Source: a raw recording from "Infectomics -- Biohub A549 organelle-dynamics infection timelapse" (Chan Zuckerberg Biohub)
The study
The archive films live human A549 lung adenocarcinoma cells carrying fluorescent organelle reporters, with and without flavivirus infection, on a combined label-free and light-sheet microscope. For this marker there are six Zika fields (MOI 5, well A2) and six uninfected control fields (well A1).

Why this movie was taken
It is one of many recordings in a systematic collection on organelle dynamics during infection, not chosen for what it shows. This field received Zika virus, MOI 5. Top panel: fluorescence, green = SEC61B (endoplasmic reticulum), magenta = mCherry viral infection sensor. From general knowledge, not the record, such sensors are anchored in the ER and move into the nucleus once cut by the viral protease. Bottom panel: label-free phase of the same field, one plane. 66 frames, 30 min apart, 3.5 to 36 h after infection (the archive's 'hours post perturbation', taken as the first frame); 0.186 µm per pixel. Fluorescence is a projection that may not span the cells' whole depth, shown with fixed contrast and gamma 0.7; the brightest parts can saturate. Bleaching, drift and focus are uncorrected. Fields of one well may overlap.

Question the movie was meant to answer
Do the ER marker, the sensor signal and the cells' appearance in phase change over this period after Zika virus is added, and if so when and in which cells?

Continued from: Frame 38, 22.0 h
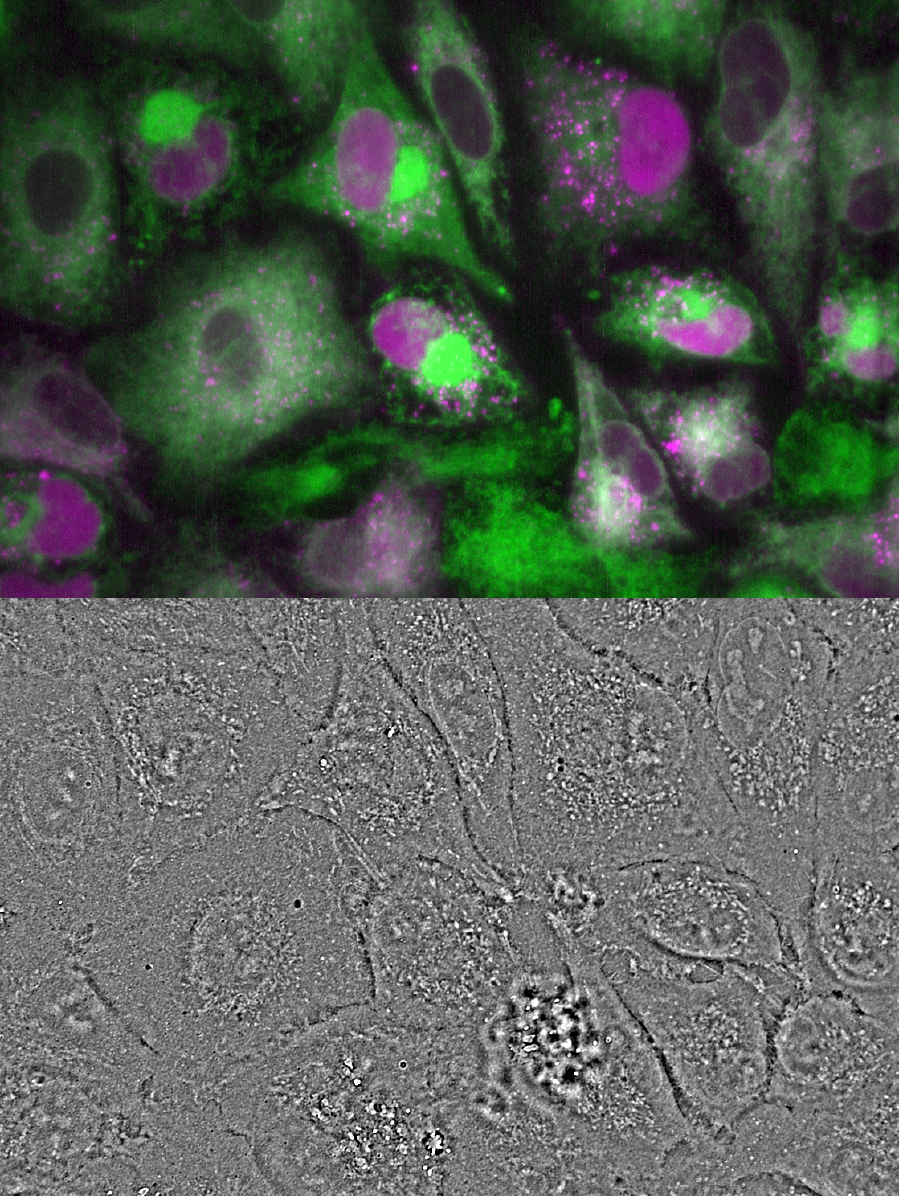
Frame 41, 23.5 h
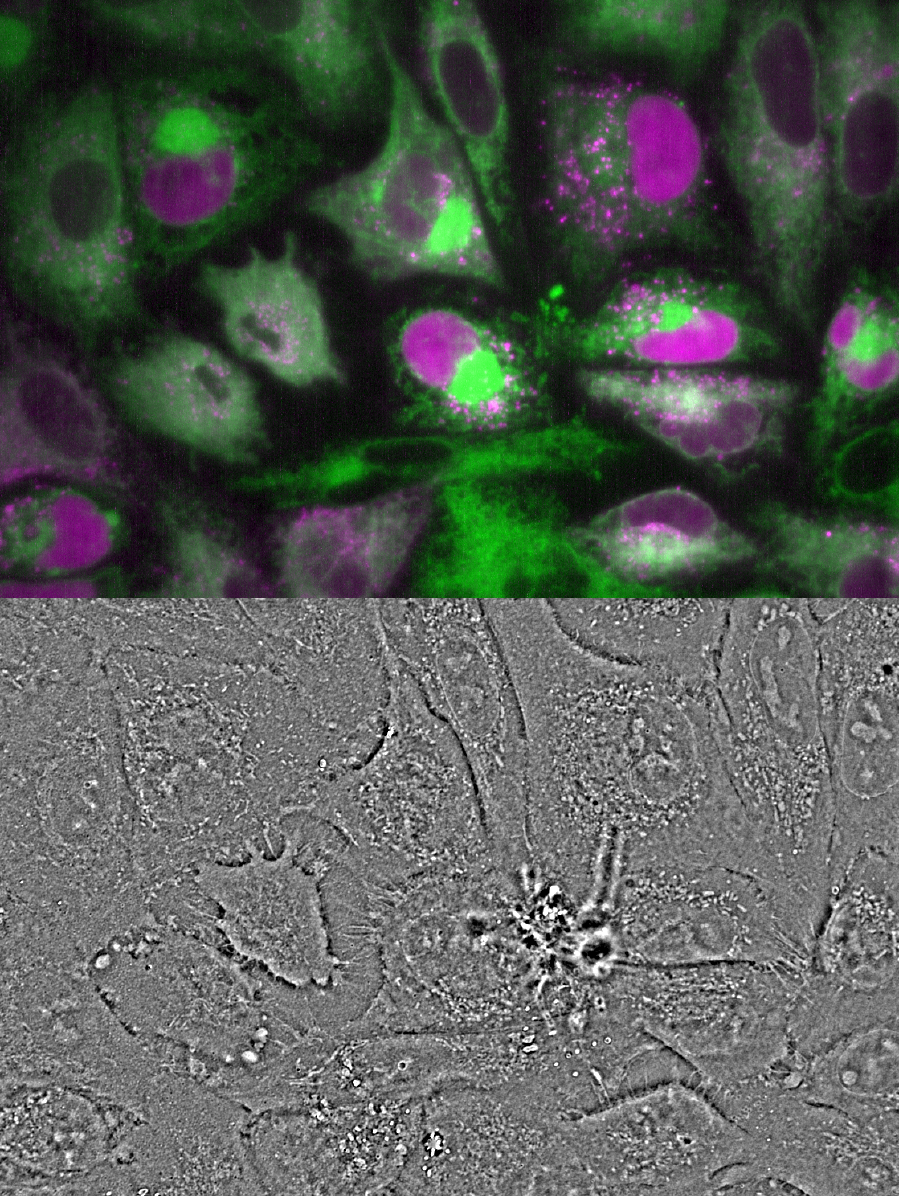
The upper elongated cell abruptly loses most of its nuclear sensor between 23.0 and 23.5 h while its cytoplasm gains sensor, so the released mCherry has probably escaped through an opened nuclear envelope. Envelope breakdown at the start of mitosis would do this, and so would rupture where the ER body presses on the nucleus; the cell is still flat with a nuclear outline, so this frame cannot decide. Neighbouring sensor-filled nuclei stay bright, arguing against focus alone. Nuclear sensor can therefore fall without infection clearing.

The large, dark-nucleus cell left of the central one divides: it rounds by 23.0 h, ringed by retraction fibres, and two daughters with spiky or blebbing margins lie apart by 23.5 h.

In the right-hand infected cell, SEC61B condenses into a smoother mass beside its curved, sensor-filled nucleus; the upper-left nucleus deepens too. In the puncta-rich cell the faint juxtanuclear SEC61B body now abuts the flattened side of the nucleus. The apoptotic remains shift to the junction beside the central cell by 22.5 h, then extend stiff projections as their SEC61B fragments shrink, fitting continued disassembly.

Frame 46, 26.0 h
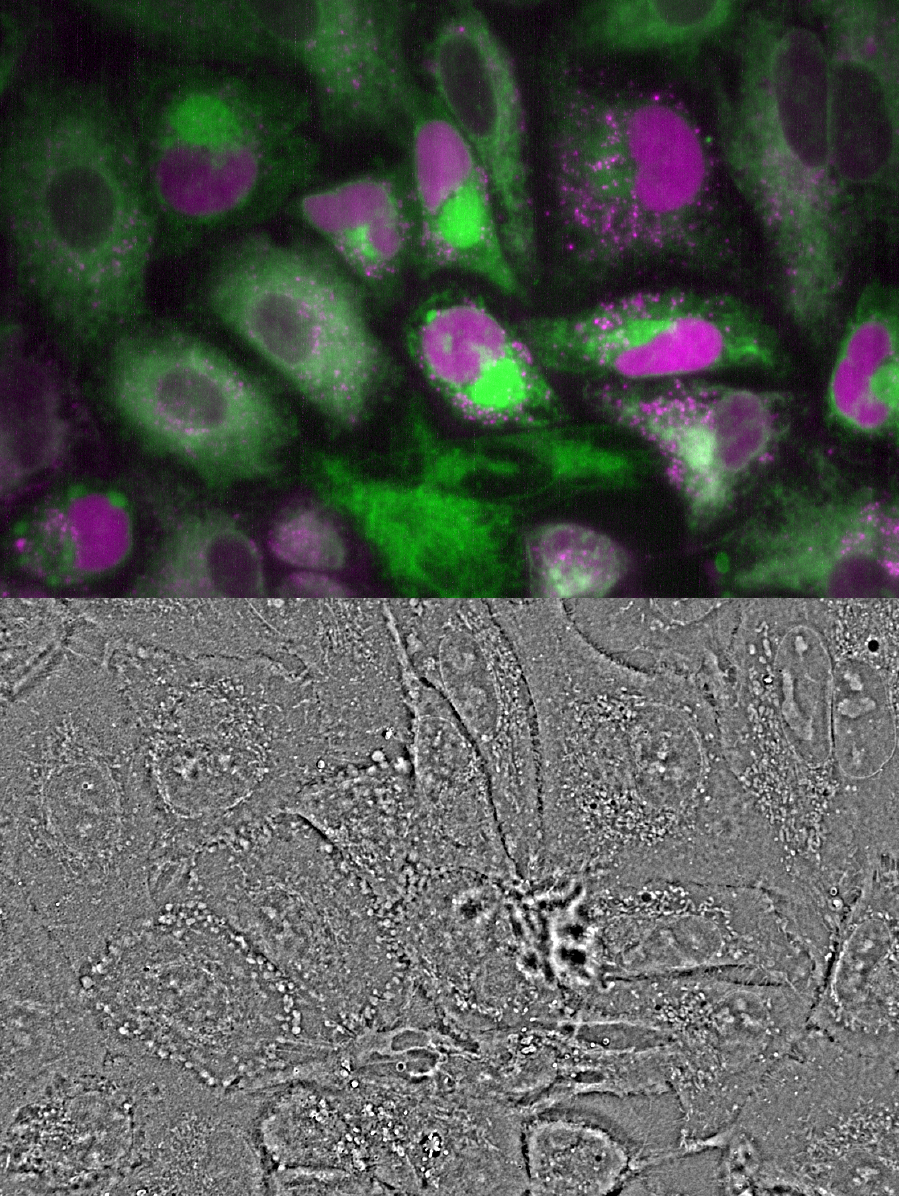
The upper elongated cell divides while carrying its viral ER body, showing that protease activity and remodelled ER do not block mitosis. It rounds at 24.0 h with sensor spread through it, splits by 24.5 h, and both daughters concentrate sensor in re-formed nuclei by 25.0 h, as released mCherry is probably re-imported. The earlier sensor loss was therefore most likely mitotic envelope breakdown, not rupture by the ER body. Inheritance is unequal: the right daughter keeps most of the compact SEC61B mass, while the left has only a small patch, which its nucleus curves around by 26.0 h.

The dark-nucleus daughters flatten by 24.0 h without clear cleavage. Along the bottom, one cell appears as two compact bodies by 26.0 h, probably after division; another rounds and loses its distinct nucleus, perhaps entering mitosis.

The central ER body persists, whereas the right-hand infected cell's mass lengthens, so these bodies remain deformable. The apoptotic remains lose SEC61B by 24.5 h but persist in phase.

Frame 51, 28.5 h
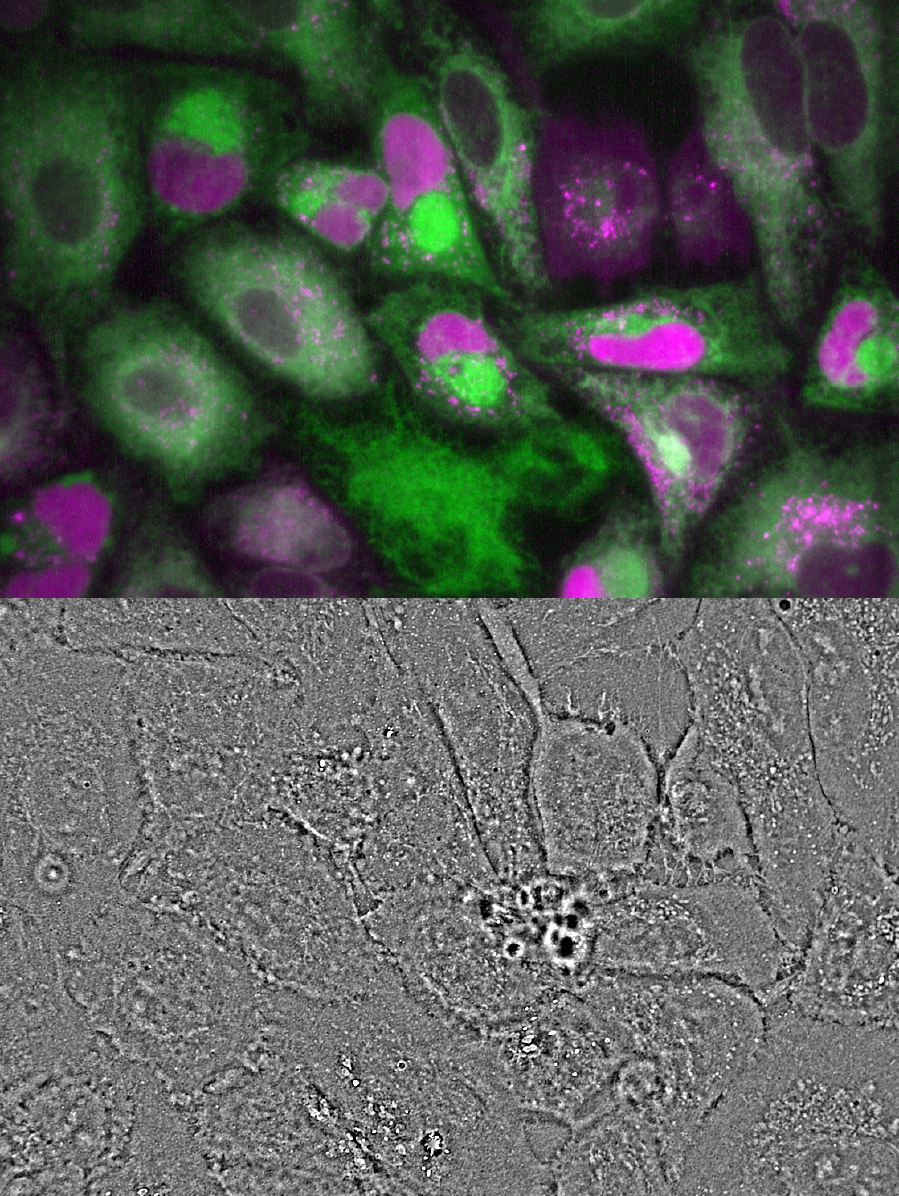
The puncta-rich upper cell, the first convincing infection candidate, enters mitosis and begins to split. Its nuclear sensor spreads through the cell between 26.5 and 27.0 h, probably on envelope breakdown, while sensor-filled neighbours stay bright. It draws in its borders but remains broad and angular, and by 28.5 h a cleft separates two unequal bodies edged by retraction fibres. Neither has regained a sensor-filled nucleus. Most puncta, and a faint SEC61B patch they encircled, go to the larger body, so infected-cell contents are again divided unequally.

Juxtanuclear ER is still being remodelled. The right daughter of the upper elongated cell rounds its mass into a smooth body, while the central cell's becomes less dense and mottled from 27.0 h, so compaction is not one-way. The cell below the right-hand infected cell condenses streaked ER into a compact body by 28.5 h, its modestly tinted nucleus curving around it, which makes it a stronger infection candidate. Another cell enters from the bottom edge with a sensor-filled nucleus beside rounded ER.

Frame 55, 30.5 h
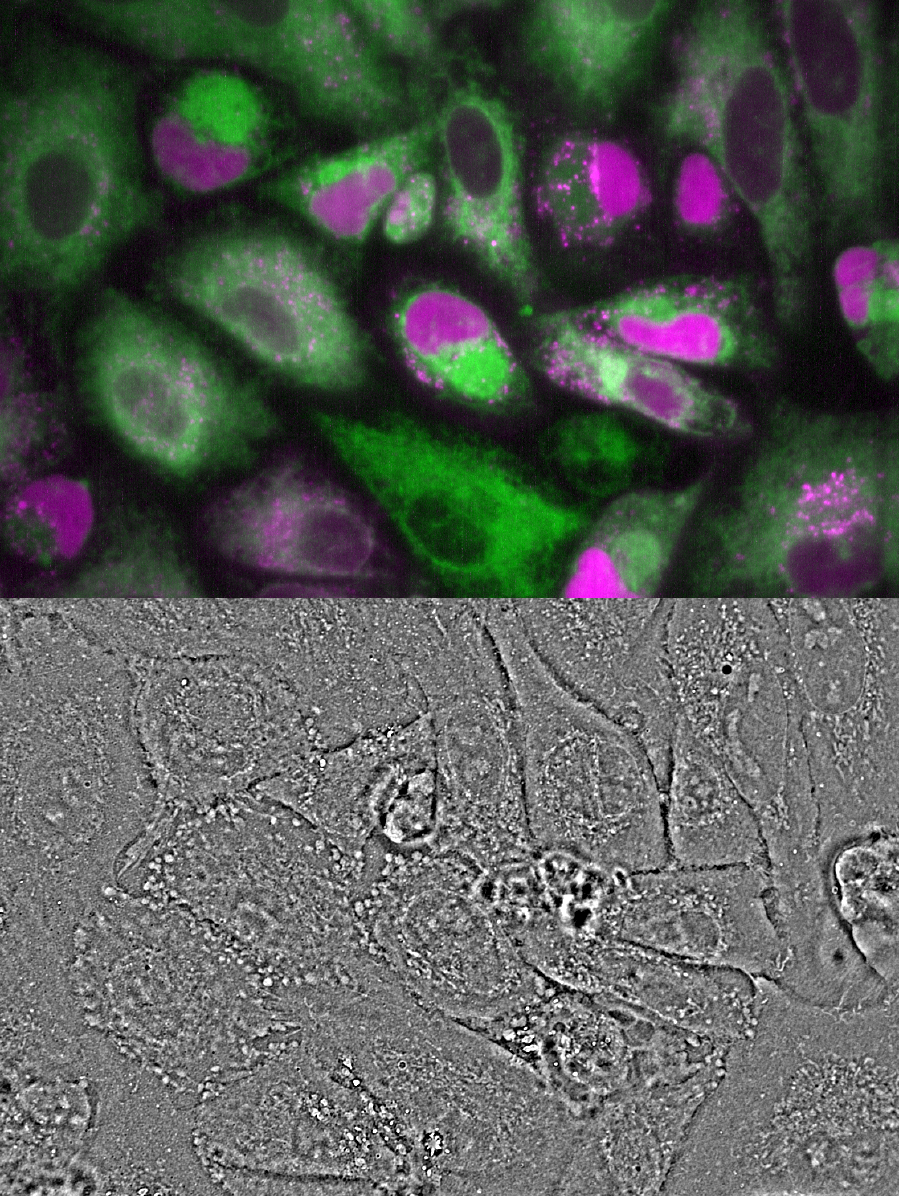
Visible death now reaches a cell with clear infection signs. The right daughter of the upper elongated cell, which inherited the compact ER body, collapses within 30 minutes: it is still spread at 28.5 h, but by 29.0 h it is a shrunken, blebbing mass, and at 29.5 h scattered SEC61B-bearing fragments. This probably is apoptosis. Its sister survives, spreading with a sensor-filled nucleus beside a rounded remnant at 30.5 h; unequal inheritance of viral ER might contribute, but the central cell keeps a large ER body and survives.

The puncta-rich cell completes nuclear division, and both daughters steadily concentrate sensor in re-formed nuclei from 29.0 to 30.5 h, supporting envelope breakdown and re-import as the cause of the earlier spread. The right-edge infected cell rounds abruptly by 30.5 h, its sensor confined to rounded nuclear lobes, favouring early apoptosis over mitosis; its fate is open. The cell below the right-hand infected one elongates while retaining its ER body.

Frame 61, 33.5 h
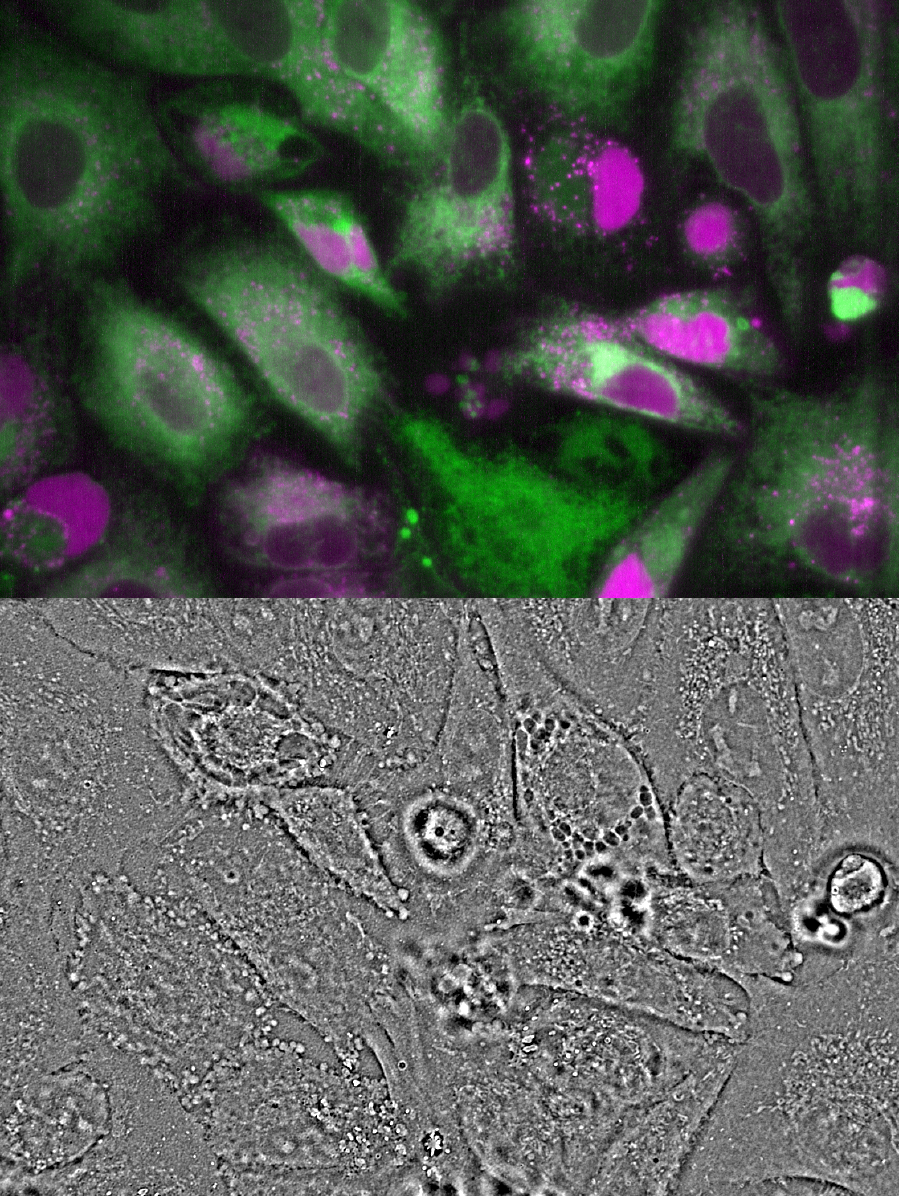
Visible death now reaches the central cell, one of the clearest infected cells. Its sensor-filled nucleus and large ER body are intact at 33.0 h, but by 33.5 h only small sensor- and SEC61B-bearing fragments and blebs remain, probably through apoptosis. Its survival therefore no longer argues against viral ER burden contributing to death. The right-edge infected cell blebs and sheds SEC61B-bearing bodies from 31.0 h, then becomes a shrunken sphere, supporting the apoptotic reading.

Two other infected cells change differently. The upper-left cell contracts from 32.0 h, and its ER mass spreads beside a large dark vacuole. Its nuclear sensor drops by about a third between 31.5 and 32.0 h and stays low, suggesting partial envelope leakage, or simply a reshaped, partly covered nucleus; no division follows. The left daughter of the puncta-rich cell keeps strong nuclear sensor and its faint ER body while round inclusions line its edge in phase from 33.0 h. By 33.5 h a fine SEC61B mesh surrounds these dark spaces, which supports swollen ER, though vacuoles of other origin pressed between ER strands would look alike. Zika-induced vacuoles are described elsewhere as a sign of paraptosis (PMC9555206).

The cell below the right-hand infected one fills its nucleus with sensor by 33.0 h, strengthening that case.

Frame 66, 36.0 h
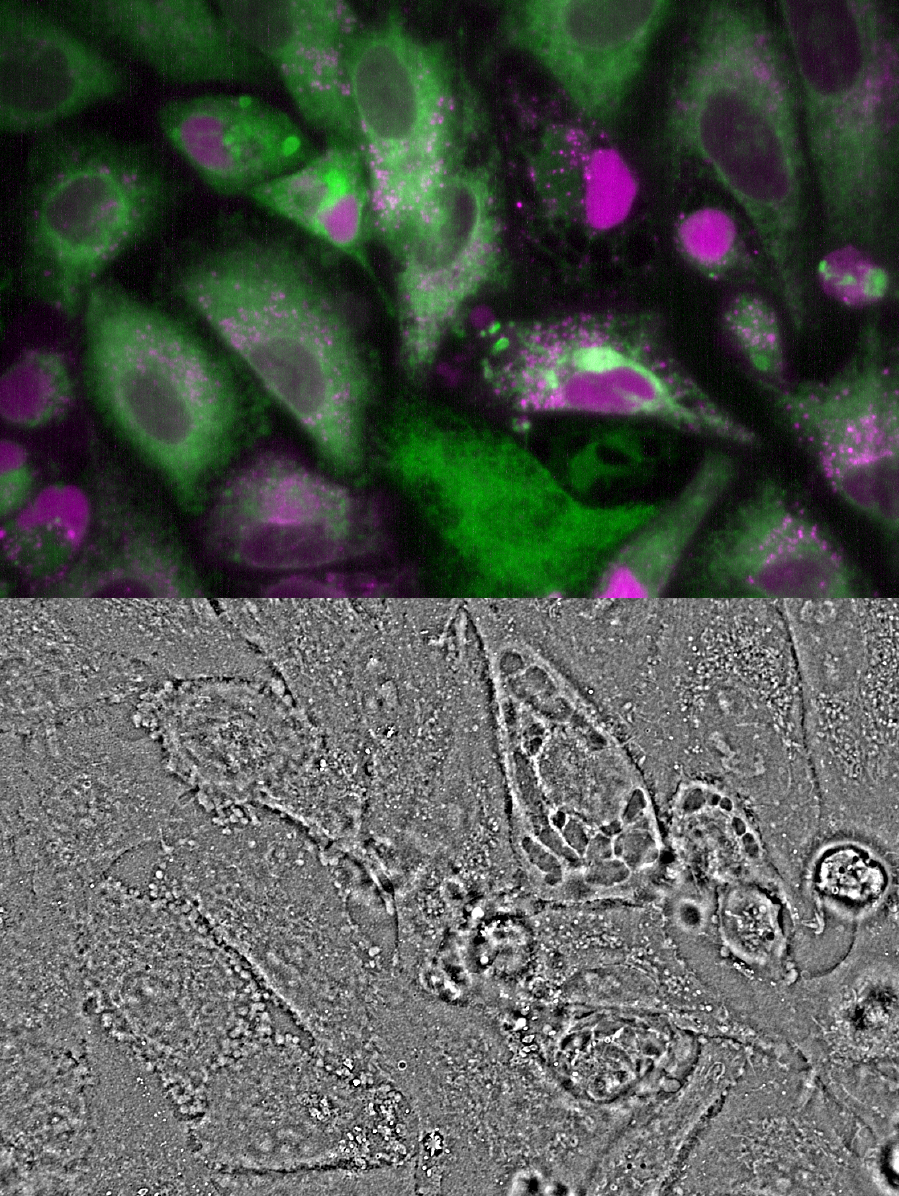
Infection now probably takes two cytopathic courses. In the left daughter of the puncta-rich cell, the small edge inclusions swell progressively into large vacuoles that fill its periphery by 36.0 h, while it stays attached with a sensor-filled nucleus and its faint ER body. SEC61B mesh outlines the growing dark spaces, supporting an ER origin, though fluid-filled endosomal vacuoles remain possible. Its sister gains similar vacuoles from 34.0 h. The cell beside the large SEC61B-rich one contracts into a vacuolated oval by 35.0 h; it shows no nuclear sensor, but low sensor expression leaves infection open.

By contrast, the right-hand infected cell shrinks abruptly by 34.0 h, and its nuclear sensor dwindles to a small spot at 34.5 h and is gone by 35.0 h, leaving a puncta-bearing body, probably dying as nuclear integrity fails. Its neighbour with the compact ER body remains spread.

The upper-left cell reflattens, loses its large vacuole and partly regains a compact, sensor-filled nucleus, so its fading was not the onset of death.

Cells still divide. The puncta-bearing lower-right cell rounds around an ER-free centre at 34.5 h and is two flat daughters by 35.0 h. At the left edge, an infected cell's nuclear sensor spreads through the cytoplasm from 34.5 h, and two rounded bodies with tinted nuclei, one holding the ER body, lie there at 36.0 h, probably another infected division. Several cells still lack convincing cleavage.

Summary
Zika virus uses the ER for translation and replication. The sensor is probably ER-anchored until viral protease frees mCherry to enter the nucleus. Until about 9 h these A549 cells mainly migrated, with lacy ER and largely dark nuclei. One puncta-rich cell's nucleus gained sensor steadily from 10 h, doubling by 14.5 h and reaching about four times its 10 h level by 23.5 h. Other cells followed asynchronously: the central and upper elongated nuclei rose gradually from about 12–14 h and were clearly filled by 18 h, and both lower-left sisters filled by 18 h, others by 19–23 h. SEC61B-bearing ER condensed from about 15–20 h into rounded juxtanuclear bodies 6–9 µm across that indented the nucleus, probably replication compartments; the puncta-rich cell formed one too, faint because its SEC61B is weak. Cells with these signs could still divide (24–25, 27–29 and probably 34.5–36 h), the sensor dispersing at mitosis and returning to daughter nuclei.

Visible damage came later. One sensor-poor cell with a dark nucleus fragmented at 22 h, its infection status unknown. Sensor-positive cells collapsed at about 29, 33.5 and 34 h, and another rounded from 30.5 h. From 33 h the puncta-rich cell's daughters vacuolated while still attached. Some cells remained flat with dark nuclei at 36 h.

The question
Largely answered for this field. All three readouts change, but only in some cells and at different times. Nuclear sensor rises first, in one cell from 10 h and in several by 18–23 h. ER condensation goes with the sensor rise in the central and upper elongated cells, starts before it in the upper-left cell, and becomes visible about 10 h after it in the puncta-rich cell. Phase shows fragmentation at 22, 29 and 33.5 h and large vacuoles by 36 h. The 3.5, 14.5, 23.5 and 36 h frames show the sequence best. In sampled frames of two uninfected fields, cells have the same sensor puncta and divide, but no nucleus fills with sensor and no such ER body forms; another Zika field repeats both. Small field-wide sensor steps at 5.5–6, 9.5, 18.5 and 34 h also occur in uninfected wells and are not biological. Attribution to single infected cells stays inferential: there is no viral stain, low sensor expression can hide infection, and cells enter, leave and divide.

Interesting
1. Infected sisters inherit ER unequally. The daughter keeping most of the ER body fragments at about 29 h, while the other survives longer. Viral load may bias fate. The unequal split is fairly certain, but causation is speculative: in the puncta-rich cell's division the daughter given the ER body survives to 36 h with vacuoles. Track many sister pairs, then stain for dsRNA, NS3 and cleaved caspase-3.

2. Cells with ER bodies end differently. The central cell fragments within 30 minutes, whereas the puncta-rich cell's left daughter keeps its body while SEC61B-bordered vacuoles fill its edge over 3 h; elsewhere Zika causes both apoptosis and paraptosis-like vacuolation (PMC9555206). The morphologies are clear, but what selects between them is unknown; reporter level or infection age could matter. Correlative electron microscopy, endogenous ER stains and endosomal markers would test vacuole origin.

3. Nuclear sensor and ER bodies can change without division. The upper-left cell's nuclear sensor drops by about a third at 32 h as the cell contracts beside a large vacuole, then partly recovers by 36 h as it reflattens, its ER body reduced to small pieces. This could be transient envelope leakage and repair, but focus, cell thickness or nuclear displacement may explain it; confidence is low to moderate. Image full volumes with a nuclear-import reporter, lamin and ESCRT-III.

